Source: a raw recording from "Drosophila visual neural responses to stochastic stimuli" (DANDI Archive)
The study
The authors change ion channel expression in single cell types of the fruit fly motion-detection circuit and ask how the timing of excitatory and inhibitory inputs relates to the speed tuning of motion detection. Mi1 is a medulla neuron that excites the direction-selective T4 cells.

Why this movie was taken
It is one of many recordings collected to measure responses of individual cell types, in control and manipulated flies, to visual stimuli. Here a living female fly has a dominant-negative Shaker potassium channel in Mi1 (Mi1_GC6f_ShDN). Mi1 neurons carry GCaMP6f (grey, brighter when calcium rises), imaged in the optic lobe by two-photon microscopy at 930 nm. One panel. Stimuli were used in the session, but what was shown during this clip, and when, is not stored; uniform flicker or horizontal stripes are probably stray stimulus light. The clip runs 0 to 59.69 s, 195 frames, about 0.31 s apart, each averaging 4 raw frames (357-1136 of 11368), so fast changes are blurred. Times assume 13 Hz; a header says 3 Hz, taken as an error. Already motion-corrected, so jumps or black margins may occur; lightly smoothed, fixed contrast, no bleaching correction. Scale and orientation unknown. The excerpt was not chosen for its content and may be uneventful.

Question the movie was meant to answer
How does calcium in Mi1 neurons with this channel manipulation vary over time during a visual stimulus session, and where in the imaged cells?

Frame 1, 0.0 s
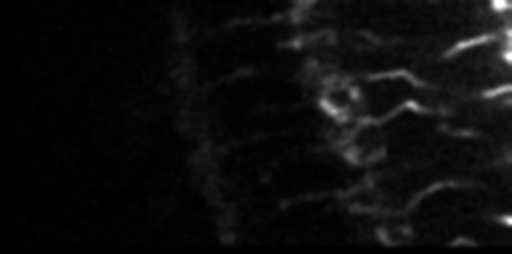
Mi1 is a columnar neuron of the fly medulla, with about one cell per visual column. From other work, it receives photoreceptor-derived signals mainly through the lamina neuron L1, depolarizes to light increments (ON), and excites T4, where the relative timing of excitation and inhibition shapes direction and speed tuning. It mostly uses graded voltage, so calcium entry follows depolarization. Shaker channels carry a fast-inactivating potassium current that helps repolarize the membrane. The dominant-negative subunit should weaken this current, possibly making Mi1 responses larger or slower; the recording asks how its calcium varies, and where.

In this frame the Mi1 neurites run roughly parallel, as expected of axons in neighbouring columns, and appear broken where they leave the optical plane. Midway along them, arbors form partial rings with dark centres, probably branches encircling a column in a middle layer such as M5, although cell bodies with GCaMP-poor nuclei are an alternative. GCaMP6f is brightest in processes at one edge of the field and faint in a diffuse band at the opposite side, perhaps another arbor layer. Expression, thickness and focus also set brightness, so one frame gives a starting pattern, not evidence of a response.

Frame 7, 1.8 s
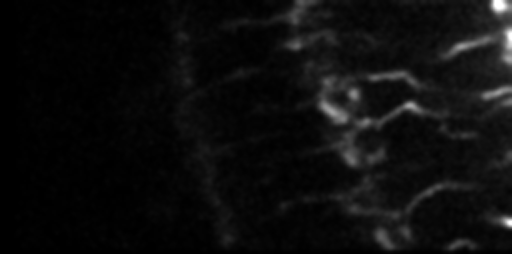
The Mi1 neurons probably go through one brief calcium rise that most of the field shares. GCaMP6f in the upper arbor ring climbs by about half at 0.9–1.2 s and its axon by about a third, then both return close to their starting level by 1.5 s. The second ring, the diffuse band and the bright processes at the opposite edge gain less at the same moment, and the lowest arbor gains about a third and keeps it. A short common depolarization would do this, since Mi1 calcium rises transiently at light onset in other work [PMC13211874]; a small tissue movement could add to it. Without a stimulus time or a control, weakened Shaker current has no readable effect.

What differs at the end is mostly which stretches of neurite are in focus. Faint processes between the middle arbors and the diffuse band come into view while other segments fade, and one arbor ring now looks like an arc plus a separate bright spot. The visible links strengthen the idea that the band is another Mi1 arbor layer, probably M9–10, and the broken ring favours branches around a column over a cell body.

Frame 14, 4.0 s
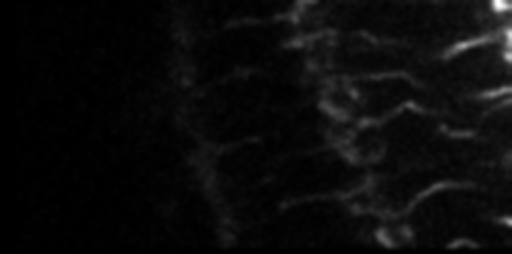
Calcium probably falls in a small group of neighbouring Mi1 neurons. From about 2.2 s the GCaMP6f signal in the upper arbor ring, its bright spot and the axon just above it fades step by step, to roughly half by 4.0 s; the adjacent bent axon also halves, and the second ring loses about 40 per cent. The lowest arbor and its curved axon hardly change, so bleaching or a general loss of light would not explain the pattern. The axons keep their course as they dim, and arbor and axon decline together, as expected if membrane depolarization, and with it calcium entry, relaxes throughout a cell.

Because each Mi1 views one point in space, a decline limited to adjacent columns could reflect a small change in the visual scene, or a slow drift in resting activity. Focus is a real alternative: an upper axon becomes clearer meanwhile, and the short segment beside the bent axon brightens until about 3 s before fading again. Without stimulus times or a control, the slow fall cannot be assigned to weakened Shaker current.

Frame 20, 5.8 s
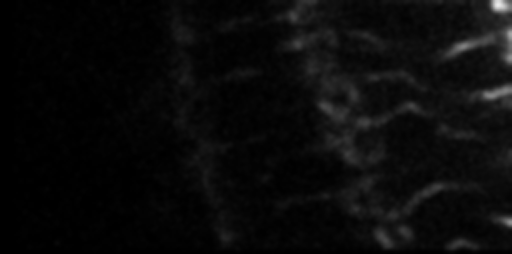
The calcium decline probably spreads to more Mi1 neurons and continues gradually. GCaMP6f dims modestly through most middle-layer arbors, the faint processes running on toward the presumed M9–10 band, and the band itself, with the lowest levels around 5.2–5.5 s. The lowest arbor, steady in the previous interval, now fades by about a quarter and its curved axon slightly, which weakens the idea of a change confined to one point in the fly's view. A wider fall in drive or resting depolarization across neighbouring columns would fit better, with calcium leaving the axon and both arbor layers together.

Most of the bright processes at the opposite edge decline too, by roughly 10 to 30 per cent; only one brightens, near 4.6 s, and it has fallen back by 5.5 s. Because the fade now reaches almost everything visible, a loss of light, bleaching or movement out of focus is harder to exclude than before, although the upper ring has lost far more since 2 s than the lowest arbor. The upper ring closes again by 5.8 s while a short axon segment blurs. No abrupt, shared transient marks a stimulus response.

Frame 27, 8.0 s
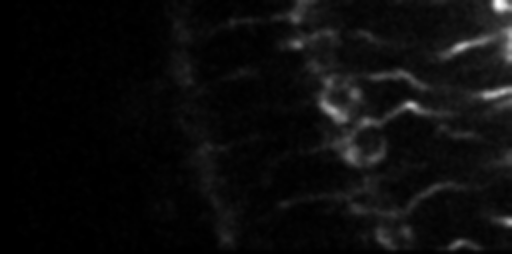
Calcium probably rises again most strongly in the same small group of neighbouring Mi1 neurons that dimmed first. GCaMP6f stays low in the upper arbor ring and the axon above it until about 7 s, then roughly doubles in both by 8.0 s. The bent axon starts to recover earlier, near 6.2 s, and its gain and the second ring's are clearest in the last frame. Arbor and axon rising together fit a renewed depolarization shared through each cell, and the reversal argues against bleaching as the cause of their earlier dimming.

The recovery is uneven rather than strictly local: the presumed M9–10 band and most bright processes at the opposite edge regain about 20 to 40 per cent between 7 and 8 s, while the lowest arbor and its curved axon gain little. A light increment that drives some columns more than others could do this, as could partly shared fluctuations in resting activity. Refocusing probably contributes, because ring outlines sharpen and a faint process beyond the uppermost arbor becomes clearer. The role of weakened Shaker current remains unresolved.

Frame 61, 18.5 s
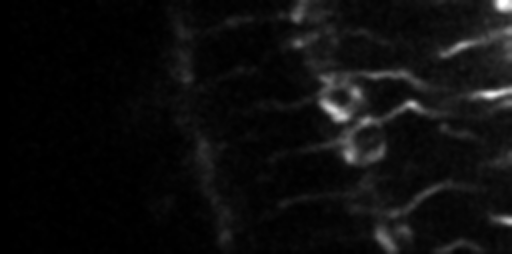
Mi1 calcium probably keeps fluctuating around a similar level rather than settling into one sustained response. GCaMP6f in the upper arbor ring and its axon peaks near 9 s, is low near 10.5 s, is high again by 11.1 s, weakens around 14.5 s, and is high at 16.3 and 18.5 s with a dip between. The second ring and bent axon follow at 16–16.6 and 18.5 s but stay flat at 11 s. At that moment the upper ring brightens together with the presumed M9–10 band, the uppermost axon and most bright processes at the opposite edge, for about a second. Repeated visual drive or resting membrane fluctuations could cause this; recurrent tissue movement could too, and no stimulus timing separates them.

The lowest arbor behaves differently, gaining about half its brightness gradually while its paired lobes become a single thick bar, and a bright patch at the opposite edge fades lastingly after 11.4 s. Such slow changes look mostly like focus. Thin processes running from both rings toward the band are clearer by 18.5 s. The second ring now joins an axon on one side and a thin process on the other, further favouring an arbor over a cell body.

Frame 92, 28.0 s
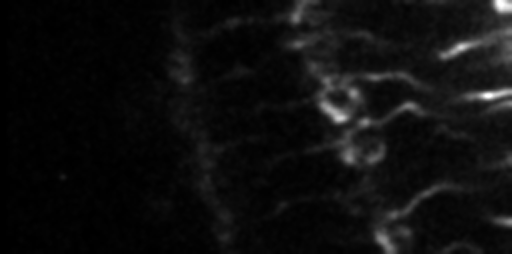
Neighbouring Mi1 neurons probably fluctuate partly independently, each with its own calcium time course, but meet in one shared rise. At 20.0 s GCaMP6f stays high in the upper arbor ring and its axon while the bent axon and second ring have already dimmed. Both pairs are low at 21.5 s and climb to a joint high near 24.0–24.3 s, when the lowest arbor and its curved axon brighten too. Within about half a second the upper pair drops by a third or more, so at 24.9 s the second ring is the relatively bright one. The order switches again at 26.5 s before both rise by 28.0 s. Each ring changes largely with its own axon, which fits voltage spreading through one cell.

Different timing in adjacent columns would fit a patterned visual input or separate resting fluctuations, and it argues against bleaching or shared light loss; the common rise near 24 s suggests some shared drive as well. Focus remains a rival explanation for part of this, because thin processes toward the presumed M9–10 band come and go. Weakened Shaker current cannot be singled out here.

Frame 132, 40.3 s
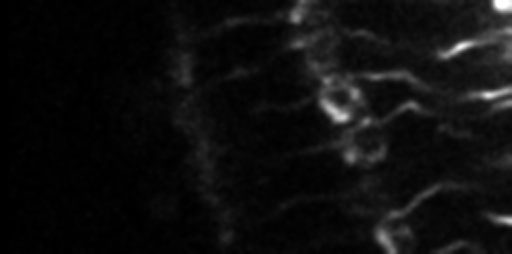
Neighbouring Mi1 neurons probably go through a shared calcium rise and fall, then separate again. GCaMP6f is low in both upper rings and their axons at 32.3 s, and the lowest arbor is also subdued. The rings climb in steps to a high at 34.8–35.4 s, with the last jump, about half again in the upper ring, taking some 0.6 s; the lowest arbor doubles a few tenths of a second later. The second ring falls back within about a second, while the upper ring stays fairly bright to 37.8 s before dropping. By 40.3 s the upper ring and its axon have rebounded strongly, while the second ring stays weak. A broad luminance change or common network input could move several columns together, with local input or resting fluctuations added.

Bright processes at the opposite edge also brighten, at 34.8 s, but are already fading while the lowest arbor is still rising. That staggered order argues against a uniform change of light. The rings brighten without changing outline, which favours calcium over a shift in focus for this event. The upper ring ends near its 28.0 s level, with no lasting loss of signal there.

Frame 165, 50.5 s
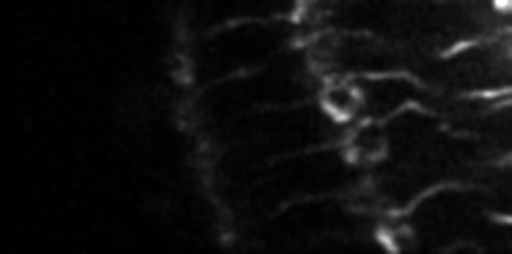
Two neighbouring Mi1 neurons probably go through another shared calcium fall, then recover one after the other. GCaMP6f peaks near 41.2 s in both upper rings, their axons and the lowest arbor, is still high in the rings at 41.8 s, has dropped sharply by 43.7 s, and is still low at 45.5 and 47.1 s. The upper ring recovers by 48.6 s, its axon more slowly, while the second ring and bent axon stay weak until 50.5 s. The lowest arbor's curved axon is relatively bright at 43.7 s, so the fall is not field-wide. A common decrease in drive to adjacent columns, followed by column-specific recovery, would fit, as would partly correlated resting fluctuations.

The lowest arbor then moves against its neighbours: it is high at 48.6 s and low at 49.8 s, just as the upper ring nears its high. Around 50 s the presumed M9–10 band briefly reaches about twice its earlier low, together with the uppermost arbor and an edge process, consistent with depolarization reaching both arbor layers in those columns. Opposite changes in nearby cells fit separate inputs, but a tilt or shift of the tissue through focus could also brighten one side and dim the other. Weakened Shaker current remains untestable here.

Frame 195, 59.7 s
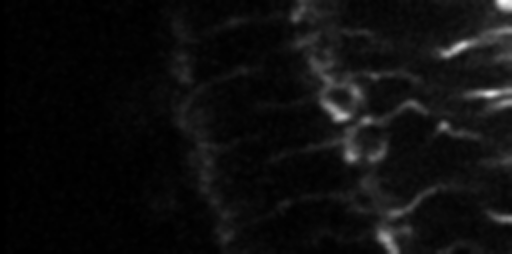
The Mi1 neuron with the upper arbor ring probably loses calcium in two steps and regains it quickly. GCaMP6f in this ring falls to a low near 53.2 s, rebounds briefly at 54.2 s, and sinks again to stay low from 55.4 to 57.2 s. It then doubles in about 0.6 s, holds near that level until 59.1 s and dips slightly by 59.7 s. The fast rise would fit renewed excitatory drive, and the ring keeps its outline through it. The ring's axon also rises, from a little over 20 to about 40 in the same units, but does not regain its 50.5 s brightness, when it stood at 54: calcium may rise more in the arbor, or the axon may be leaving focus.

Neighbours again differ. The second ring and bent axon brighten mainly at 59.7 s, as the first ring dips. The lowest arbor is bright to 54.2 s and again near 56.5 s with a dip between, and dims by a third or more around the time the upper ring rises. A short segment beside the bent axon brightens abruptly at 56.9 s, just before that rise. The presumed M9–10 band is strongest at 58.5 s, and a process curving into it is clear at 59.7 s, supporting their continuity. Fluctuation is column-specific to the end, but its cause, visual, intrinsic or partly focal, and any effect of weakened Shaker current remain unresolved.

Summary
Mi1 is a columnar medulla neuron that, from other work, depolarizes to light increments and excites T4. GCaMP6f reports the calcium that follows this largely graded depolarization. Here Mi1 axons run side by side into ring-shaped middle-layer arbors, with thin processes continuing to a faint band, presumably M9–10.

The Mi1 cell with the upper ring fluctuates throughout. After a brief high at about 1 s its calcium falls from about 2.2 s, stays low until about 7 s and recovers by 8 s. Repeated rises follow, with strong highs near 35, 41, 50 and 58 s and deep lows near 5, 32, 44–47 and 56 s. Highs last roughly one to a few seconds and do not decline over the minute, which argues against bleaching. The neighbouring cell with the second ring often joins it (24, 35 and 41 s, and the fall by 43.7 s) and sometimes diverges (20.0, 40.3 and 48.6 s). The lowest arbor is more separate: it joins near 24, 35 and 41 s, moves oppositely near 50 and 58 s, and more than doubles over the minute while its outline changes, so part of that gain is probably focus.

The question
The movie answers this partly. Mi1 calcium probably varies irregularly over seconds, by roughly two- to fourfold in signal in the upper arbor ring, and less in its neighbours, generally with their axons. The frames at 0.0, 4.0 and 18.5 s show the first fall and later high, and those at 40.3 and 59.7 s show neighbours differing. Both upper rings keep their outline between lows and highs seconds apart, which favours calcium over focus for the fast changes. The presumed M9–10 band varies with the upper ring, briefly doubling near 50 s, and the bright processes at the opposite edge follow in part, including a gain at 34.8 s.

The movie cannot say whether stimuli drove these changes, because their timing is not stored. In one control recording from the same dataset nearly all Mi1 processes rise and fall together, about 5 s high and 5 s low, and one other fly with the same channel manipulation has shared peaks about every 10 s. No such regular common cycle appears here. Because the stimuli in those clips are also unknown and may differ, this does not show an effect of weakened Shaker current. Averaging blurs fast responses, and slow focus drift is uncorrected.

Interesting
1. Neighbouring Mi1 cells are only partly synchronized. Shared input may combine with column-specific input or resting fluctuations. I am moderately confident of the pattern and unsure of its cause. Recording in darkness and under uniform light, with a calcium-insensitive red marker to correct for focus, would separate these.

2. The upper-ring cell alternates between low periods of several seconds and shorter highs, and the highs near 35 and 41 s exceed the early ones. Weakened Shaker current could make resting voltage less stable, but this is a guess; behavioural state or visual input could do the same. Matched control flies shown the same stimulus, voltage imaging and tracking of the fly's movement would test it.

3. Axons lose brightness relative to their arbors: in all three arbor and axon pairs the ratio falls by about 40 per cent over the minute, with the upper axon clearly dim at 59.7 s. A steady change in every pair looks more like slow movement through focus than a different calcium response in arbor and axon. Fast volumetric imaging of single labelled Mi1 cells, with a structural marker, would decide.

